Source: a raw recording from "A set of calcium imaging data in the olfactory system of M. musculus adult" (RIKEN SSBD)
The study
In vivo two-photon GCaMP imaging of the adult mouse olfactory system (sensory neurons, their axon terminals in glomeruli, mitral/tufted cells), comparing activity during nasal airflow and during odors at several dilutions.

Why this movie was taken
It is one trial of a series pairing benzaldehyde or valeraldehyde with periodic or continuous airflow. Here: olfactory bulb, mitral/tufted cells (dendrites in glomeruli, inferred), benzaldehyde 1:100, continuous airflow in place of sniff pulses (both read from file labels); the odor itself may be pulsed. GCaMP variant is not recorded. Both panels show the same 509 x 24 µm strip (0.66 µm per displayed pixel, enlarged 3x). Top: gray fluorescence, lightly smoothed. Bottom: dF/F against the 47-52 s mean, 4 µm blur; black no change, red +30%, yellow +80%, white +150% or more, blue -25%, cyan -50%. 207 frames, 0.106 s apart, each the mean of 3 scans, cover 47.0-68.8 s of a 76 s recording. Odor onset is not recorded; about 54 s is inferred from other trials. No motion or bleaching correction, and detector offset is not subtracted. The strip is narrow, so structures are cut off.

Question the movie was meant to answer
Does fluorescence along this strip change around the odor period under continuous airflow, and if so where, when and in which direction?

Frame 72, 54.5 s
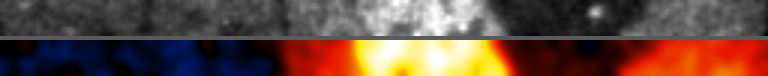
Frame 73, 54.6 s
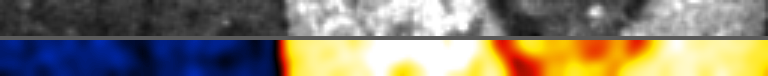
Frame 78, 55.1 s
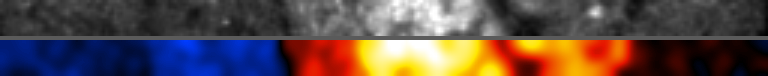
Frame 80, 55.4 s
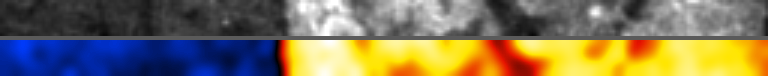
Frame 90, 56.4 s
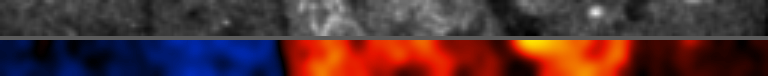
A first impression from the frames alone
The earliest, strongest responder ignores the pulse rhythm, passes through reference and ends suppressed. Seen: this patch leads at 54.5 s and exceeds 150%, then falls almost steadily through bursts 2-10, crosses reference near 57.5 s and stays roughly 10-20% below to the end. Two neighbors on either side burst throughout, so the input is probably still pulsing. Notes say it follows valeraldehyde pulses, so its lack of rhythm depends on the stimulus. Known: receptor neurons adapt under strong odor. Inference: adaptation could remove the rhythm, but a sign reversal lasting over 10 s needs lost tonic airflow drive, lasting inhibition or depolarization block followed by recovery failure. A strongly driven glomerulus would then report odor onset and its absence afterwards, rather than each pulse.

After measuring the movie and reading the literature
Strongly driven glomerulus stops following pulses, then dims
In one mouse smell-center strip, in 2 of 2 trials with strong benzaldehyde, the region that reacted first gave one large response, faded within about three seconds while its neighbors followed all ten pulses, and then stayed dimmer than before the odor to the end of the clip, about ten seconds; the cause was not tested.

Untested first: the cause. No dilution series, receptor-axon imaging or probe pulse exists here, and everything below comes from one strip in apparently one mouse.

A glomerulus is where receptor neurons of one type meet mitral/tufted dendrites. During ten visible benzaldehyde pulses, a patch at about 240-335 µm responds first in 2 of 2 benzaldehyde trials, by less than one frame. It makes one large response, decays with a time constant near 1 s, and shows no clear pulse peaks after about the fourth pulse, while regions on both sides burst throughout. Modulation at the pulse frequency is 0.008-0.024, against 0.43-0.56 in neighbors and 0.48 in the same pixels under valeraldehyde trial 116. A small late residual exceeds baseline; neighbor scatter explains half to three quarters of it, so weak following is not excluded. Loss of rhythm therefore belongs to the odor-glomerulus pair.

In both trials the patch crosses baseline at 57.7-58.0 s, during the odor, and stays below to the end: shallow at first, a step down when pulsing stops, a minimum of -19 to -21% at 65-66.5 s, then partial recovery. In 4 of 4 valeraldehyde trials this patch does not undershoot.

Two results narrow the reading. Both faithful benzaldehyde neighbors also undershoot after the odor, and the left one is as low as the patch at 64-67 s. That left neighbor also adapts and undershoots with valeraldehyde in 4 of 4 trials. Post-odor suppression is thus common in this strip and does not need loss of rhythm. What remains special to the patch is near-complete loss of pulse following and a negative sign already during the odor.

Receptor adaptation or spike failure followed by missing ongoing input fits best. The patch is airflow-driven, basal activity is known to depend on airflow (PMC13116878), and the nearest paper opened, PMC8059884, shows concentration-dependent adaptation and loss of coupling in the glutamate input. Circuit inhibition remains a serious rival (PMC8474650), favored by the shared undershoot and the late deepening. Block of mitral/tufted cells fits poorly because calcium falls.

Could processing create it? Averaging three scans cannot remove a 0.6 s rhythm that the same processing preserves elsewhere. Color clipping hides true peaks, and unsubtracted offset shrinks the depth but cannot reverse the sign. The clip stops at 68.8 s of 76 s, so full recovery is unseen. Axial focus and blood volume were not measured, though kept texture and odor specificity argue against them.

The source paper could not be read; the file name suggests these traces may be plotted there. The observation is real and repeats; its parts are largely known.

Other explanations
1. Inhibition within or between glomeruli, or cortical feedback (about 28% as main cause; likely contributor). For: N and R undershoot after following faithfully, N with valeraldehyde too (4 of 4); all share a drop at odor end, and scattered light from N and R predicts only -0.03 of P's -0.06 to -0.07 step. Against: no pulse-locked dip in P large enough to see; P and the persistently bright dim zone are positively, not negatively, correlated after odor (+0.49, +0.24).
2. Depolarization block of M/T cells (under 5%): should leave dendritic calcium high, whereas it falls below baseline (inference). Block in receptor neurons belongs to the main explanation.
3. Local focus shift, bleaching or blood-volume change (about 5%): texture is kept and the effect is odor-specific and repeats; P texture correlation does fall to 0.83, as any activity change could cause, and slow hemodynamic dimming is not excluded. Axial shift was not measured directly.
4. Odor lingering on the mucosa (few percent): could smooth the rhythm, but predicts a plateau, not a fall below baseline.

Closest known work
Nearest opened: PMC8059884 (abstract and long passages read). Same: at higher concentration, inhalation-following glomerular input to M/T dendrites becomes strongly adapting and less coupled (coherence 0.86 to 0.56); a glomerulus may follow one odor and not another; suppressed calcium comes with suppressed glutamate. Left as new: strong excitation passing through baseline during the odor into about 10 s of suppression under continuous airflow, not described in the passages read.
PMC5719977 (passages): mitral cells adapt to 40 s odor in proportion to initial strength; cell bodies, no pulses.
PMC4585128 (passages): 30 s odor habituates glomeruli for minutes, attributed to receptor neurons; probe responses, not baseline.
PMC8474650 (passages): adaptation arises in the bulb with stable input; supports rival 1.
PMC13116878 (passages): basal glomerular activity depends on airflow and receptor neuron firing.
PMC4672005 (passages): M/T adaptation resembles lower concentration.
PMC4219419 (passages): mentions rapid tufted cell adaptation in long stimuli.
PMC6666444, Lecoq 2009, "Peripheral adaptation codes for high odor concentration in glomeruli": could not be opened; title only, possibly the nearest precedent.

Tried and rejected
- "Recovers last": dropped as a firm claim. P has a later minimum, but N is equally low at 64-67 s in both trials; P is lower than N only at 68-69 s (-0.15 vs -0.11; -0.13 vs -0.01).
- "No rhythm at all": late residual modulation exceeds baseline; scatter fits most of it in 112 and half in 113, with inconsistent signs.
- Scatter as the whole odor-end step: predicts under half.
- Dim-zone activity as the source of suppression: correlation has the wrong sign; it does not rule out inhibition.
- Drift, duplicates, global bleaching: not the cause.
- Absolute floor against airflow troughs in 118 and 119 (P/L1 0.77-0.80 vs 1.21): fits lost drive, but offset, brightness and L1 activity differ among trials, so not relied on.
- First color decode overstated small negatives; corrected and checked against gray (slope 1.00-1.01 for benzaldehyde).
- Soma centroid moved up to 1.5 pixels as its surround brightened; texture registration used instead.

